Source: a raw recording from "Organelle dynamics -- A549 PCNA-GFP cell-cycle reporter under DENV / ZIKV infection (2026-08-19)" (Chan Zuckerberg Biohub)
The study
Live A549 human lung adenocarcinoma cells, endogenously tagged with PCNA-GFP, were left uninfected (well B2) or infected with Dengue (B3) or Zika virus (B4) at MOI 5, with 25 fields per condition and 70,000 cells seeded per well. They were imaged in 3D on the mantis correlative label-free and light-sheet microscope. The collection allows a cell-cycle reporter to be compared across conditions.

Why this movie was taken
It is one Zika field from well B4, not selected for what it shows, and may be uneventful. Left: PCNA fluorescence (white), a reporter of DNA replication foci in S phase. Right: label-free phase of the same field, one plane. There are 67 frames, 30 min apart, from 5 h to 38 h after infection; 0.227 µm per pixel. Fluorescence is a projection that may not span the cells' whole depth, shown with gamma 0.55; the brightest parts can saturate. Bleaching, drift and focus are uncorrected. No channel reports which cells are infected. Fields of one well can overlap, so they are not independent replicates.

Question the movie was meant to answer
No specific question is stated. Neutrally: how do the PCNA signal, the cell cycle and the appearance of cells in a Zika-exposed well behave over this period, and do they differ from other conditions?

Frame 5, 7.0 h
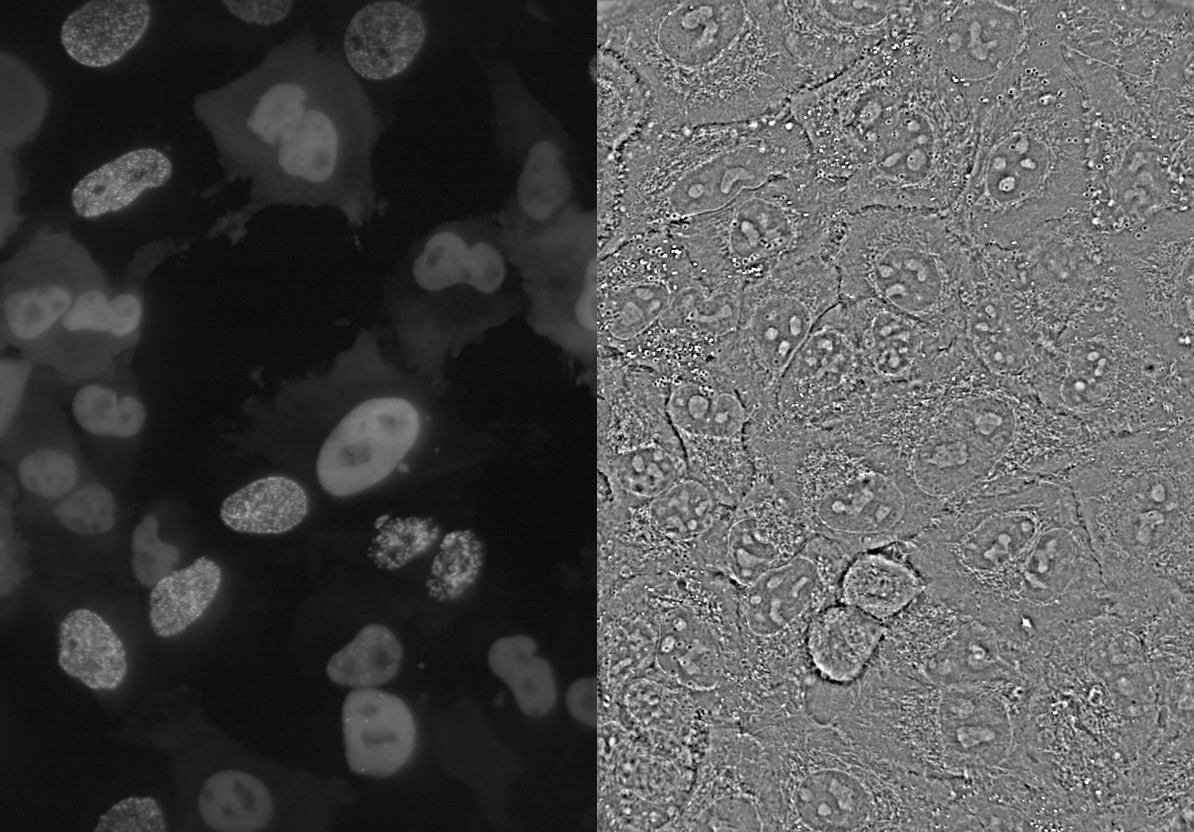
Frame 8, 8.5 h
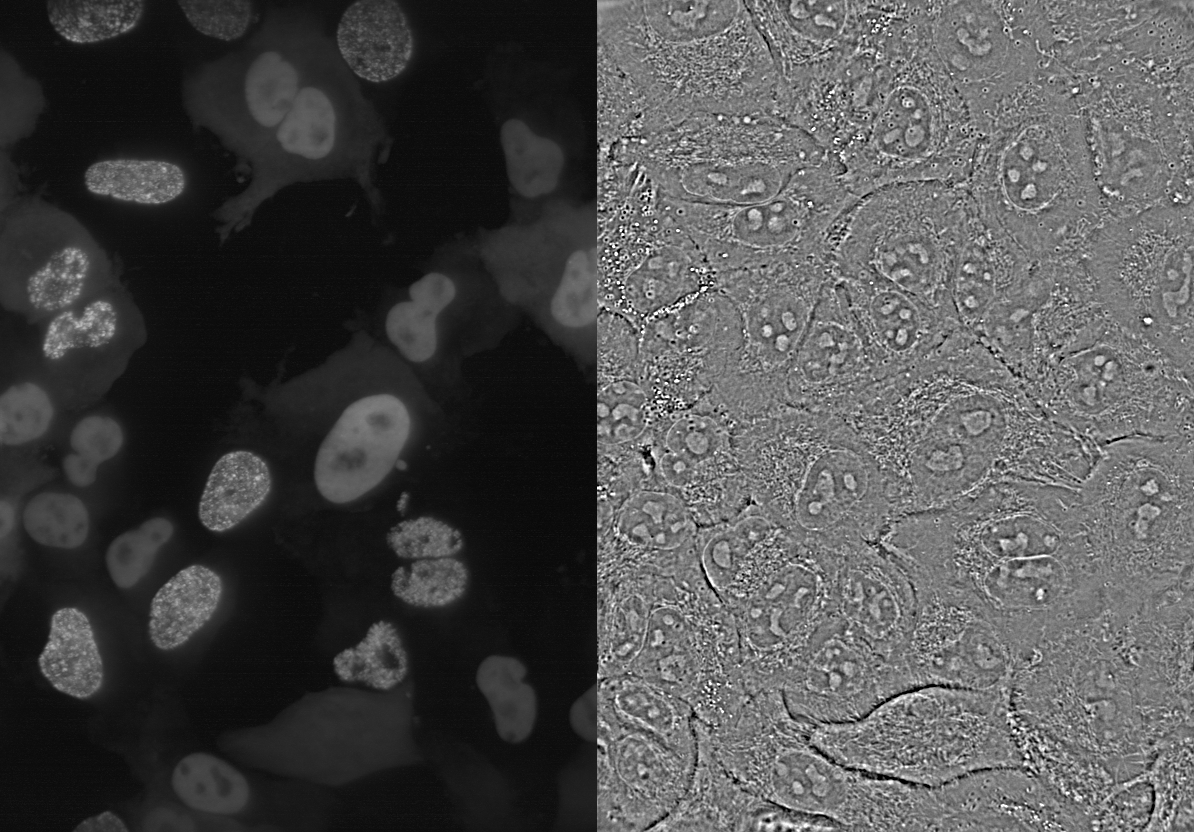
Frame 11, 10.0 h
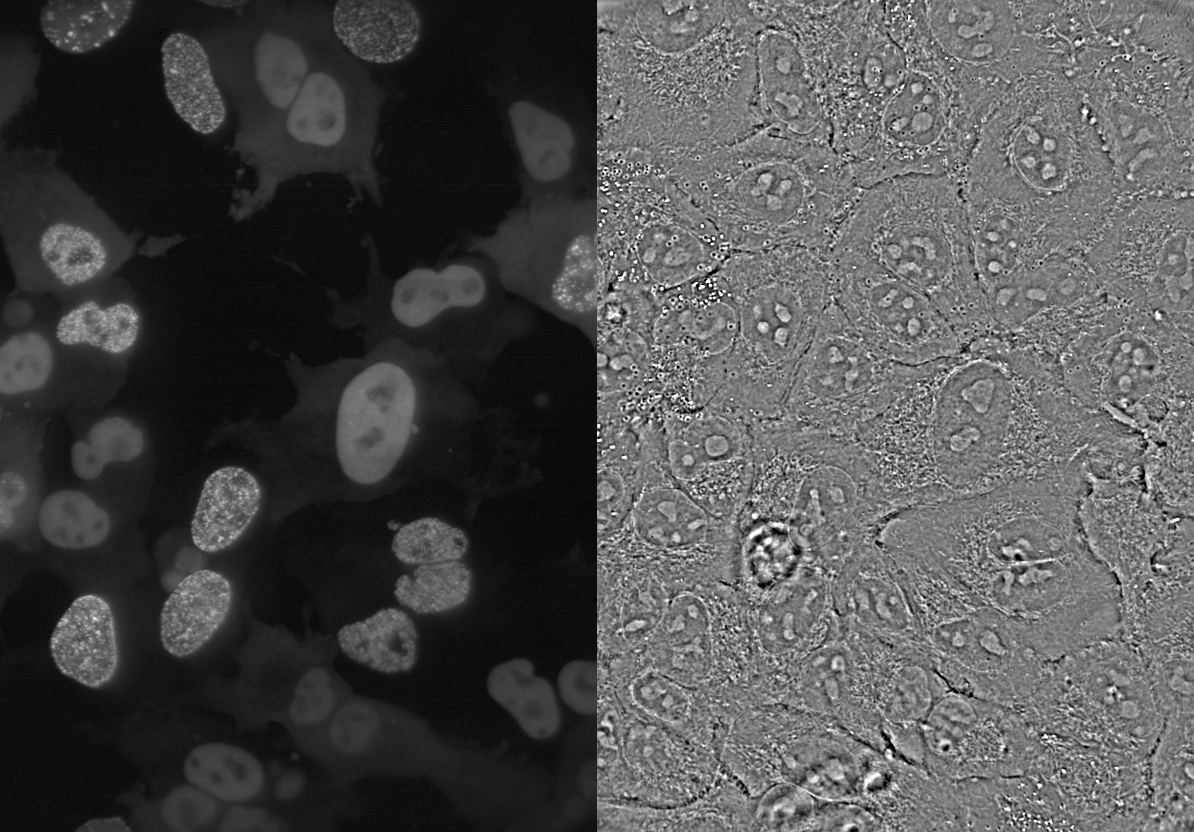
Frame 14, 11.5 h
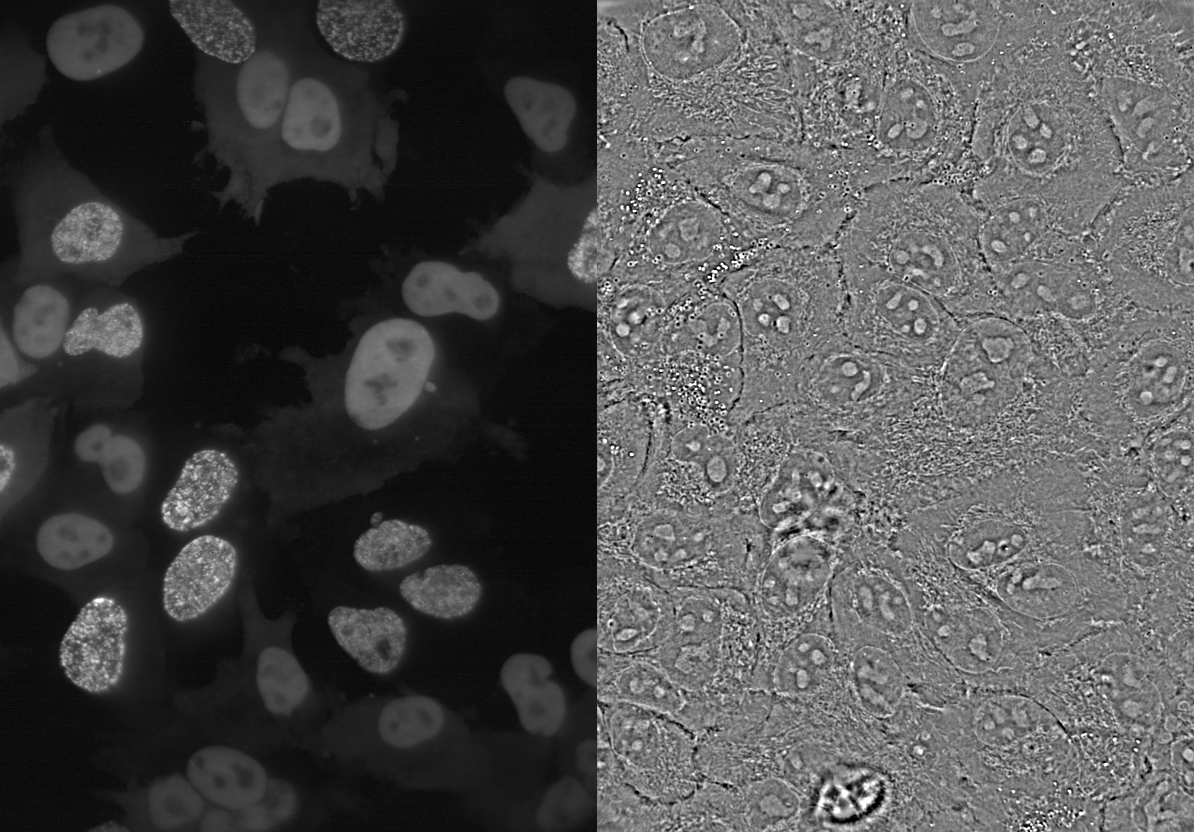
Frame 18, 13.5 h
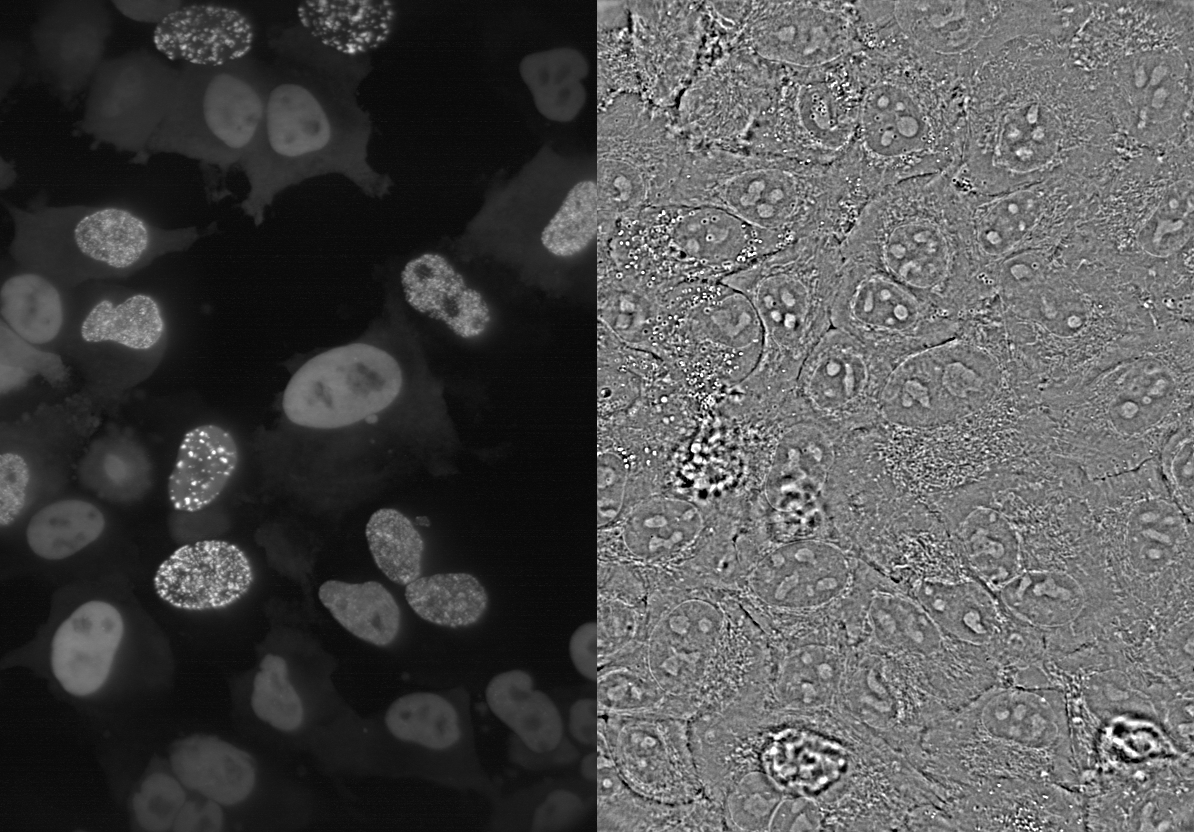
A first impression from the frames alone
Both nuclei of one cell fade and regain PCNA foci together twice during a roughly 30 h S phase that ends in death. Seen: foci appear in both nuclei by 6.5 h, weaken in both at 25.5-26.5 h and return by 27 h. They thin to pinpoints on a raised diffuse pool near 29.5-32 h, sharpen at 33 h, and the cell dies from 36.5 h. Known: S phase normally advances to coarse late foci and ends once. Inference: a shared cytoplasmic factor, such as checkpoint kinase activity, nucleotide supply or a stress signal, could unload or idle forks in both nuclei and then let them restart. Shading or lensing by rounded cells is a serious alternative, because a horizontal shading band crosses another nucleus at about the same time.

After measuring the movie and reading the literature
DNA replication foci vanish and return in Zika well
In one two-nucleus cell in a Zika-exposed well, the bright spots marking DNA copying dimmed and came back in both nuclei at the same moments, twice, before the cell died; one other cell in that well did so once, and none was found in two uninfected fields or one dengue field, although too few cells were counted to blame the virus.

PCNA is the sliding clamp of replication; bright nuclear foci mark DNA being copied and normally disappear once, at the end of S phase. Stated first: loss of foci is not shown to stop DNA synthesis, and no marker shows that these cells were infected.

The cell has two nuclei and a micronucleus. All have foci at frame 4, and the cell collapses as one at frame 64. Focal contrast halves in both nuclei at frame 42, stays low for three frames, and recovers by frames 45-46. It falls again at about frames 50-55, recovers at 56-57, then declines until death. Frame-to-frame changes in the two nuclei correlate at 0.82 with no lag; none of three neighbouring S-phase nuclei dips the first time.

Could the image produce this? The movie is a projection that may miss part of the depth and is compressed by gamma. A projection cannot give total PCNA, and B's summed signal did fall. Rims softened, bands cross nucleus A, and dimming in place is what an optical effect would also give. Against that, a neighbour in the same image rows kept its contrast and foci kept their width. Foci return at many of the same sites: map correlation 0.67 and 0.58 across the two dips, mirrored null 0.35-0.42. The first reader's raised diffuse pool is weak here.

One other nucleus, in Zika field 0112, dipped once for two frames. There nucleoplasmic signal rose, bright pixels fell, the mean fell about 7%, and sharp nucleolar holes appeared: a clearer case of PCNA leaving foci.

So there are 3 events in 2 cells of one well. In late S-phase tracks, 0 of 35 uninfected and 0 of 5 dengue dipped by the strict rule; a looser rule flags isolated control frames. Another Zika field had none. This suggests, but does not show, a link to infection. Two of three dips began as a touching cell died, yet other deaths beside S-phase nuclei had no effect.

The 29.5 h S phase is long, but uninfected nuclei already take 14-18.5 h.

The best reading is a reversible whole-cell change that removes PCNA from foci. The mechanism is untested. The nearest opened paper shows that the integrated stress response reversibly slows forks within an hour (PMC7366693); Zika raises its upstream mark in A549 at about 24 h, but without translation arrest (PMC10653888). What remains new is the repeated, synchronous, in-place loss and return. The 3D stacks, an infection marker and EdU would test it.

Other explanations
1. Shading, defocus, lensing or the projection, about 15-20% for the main cell. For: faint horizontal bands cross A, both rims soften (A more), B's summed signal falls, and foci stay in place, as an optical dimming would give. Against: same-row neighbour C unaffected, focus width unchanged; in field 0112 nucleoplasm rises as foci fall and nucleolar holes are sharp.

2. Stress from a dying neighbour, about 20%. For: field 0112's dip begins as the touching cell bursts (frames 59-60); the main cell's second dip begins as adjacent nucleus D's cell dies (frames 49-50). So 2 of 3 dips coincide. Against: no touching death seen at the first dip (frames 40-42); a touching neighbour died at frames 23-24 with no dip; nucleus C did not dip at frame 50 when D died (0.204). Deaths are frequent.

3. Light damage or generic energy or nucleotide failure, not viral, about 30%. For: the main cell was dying; uninfected tracked S phases are also long, about 14-18.5 h. Against: 0 of 35 late uninfected S-phase tracks dipped.

4. Normal S-phase pattern change, under 5%. It explains nucleus F at frame 20, not two losses with return to the same sites.

5. Two adjacent cells rather than one binucleate cell, about 5%. Against: same-frame S entry, joint collapse at frame 64, one perinuclear granular zone between them. No membrane marker tests it.

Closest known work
Nearest opened: PMC7366693 (passages). Activating the integrated stress response lowers EdU incorporation and slows forks within 1 h, reversible by blocking eIF2alpha kinases or re-activating eIF2alpha. Same: fast reversible replication block. Differs: drugs, EdU and DNA fibres, no PCNA time course in the passages read, no repeated bouts, no flavivirus. Left as new: repeated in-place loss and return of PCNA foci in single living cells, and its synchrony in two nuclei of one cell.

PMC10653888 (opened in passages): ZIKV and DENV4 induce PKR-dependent p-eIF2alpha in A549, after 12 h and peaking at 24 h. Same cells and time window. Differs: no DNA replication; no translation arrest with ZIKV.

Not opened, abstract openings only: PMC8691090 (FAM111A and the clamp-loader subunit RFC3 restrict ZIKV in A549); PMC9606669 (Zika, DNA breaks, DNA-PKcs); PMC7619400 (excess synthesis without checkpoint depletes PCNA/RFC). None describes fading and return of foci in the text seen.

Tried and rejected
- First two automatic segmentations fragmented or mis-tracked focal nuclei; replaced by hand-placed centres plus thresholds, checked on overlays. A's masks include a grey neighbour in some frames (trimmed), lose its dim upper tip around frames 49-51, and overlap debris at frames 53-54 and 60-63, so A's total and rim values are unreliable. B's are clean for frames 35-59.
- Dip detector: finds A, B and field 0112, so it has sensitivity. It also flagged F at frame 20 (normal early S) and frame 64 (death). At a looser threshold (30% drop) it flags isolated frames in uninfected 0136 (3 tracks), dengue (1) and Zika 0022 (1), so only the strict threshold is quoted as zero; shallower dips in controls are not excluded.
- 'S phase doubled by Zika': not established. Uninfected tracked S phases 14-18.5 h, dengue 16 h, another Zika-well nucleus about 12 h.
- 'A neighbour's death triggers the fade': 2 of 3 dips coincide, 1 does not, and two deaths beside S nuclei gave no dip.
- Could not be run: EdU, original 3D stacks, infection marker, and neighbour controls through the whole second dip.

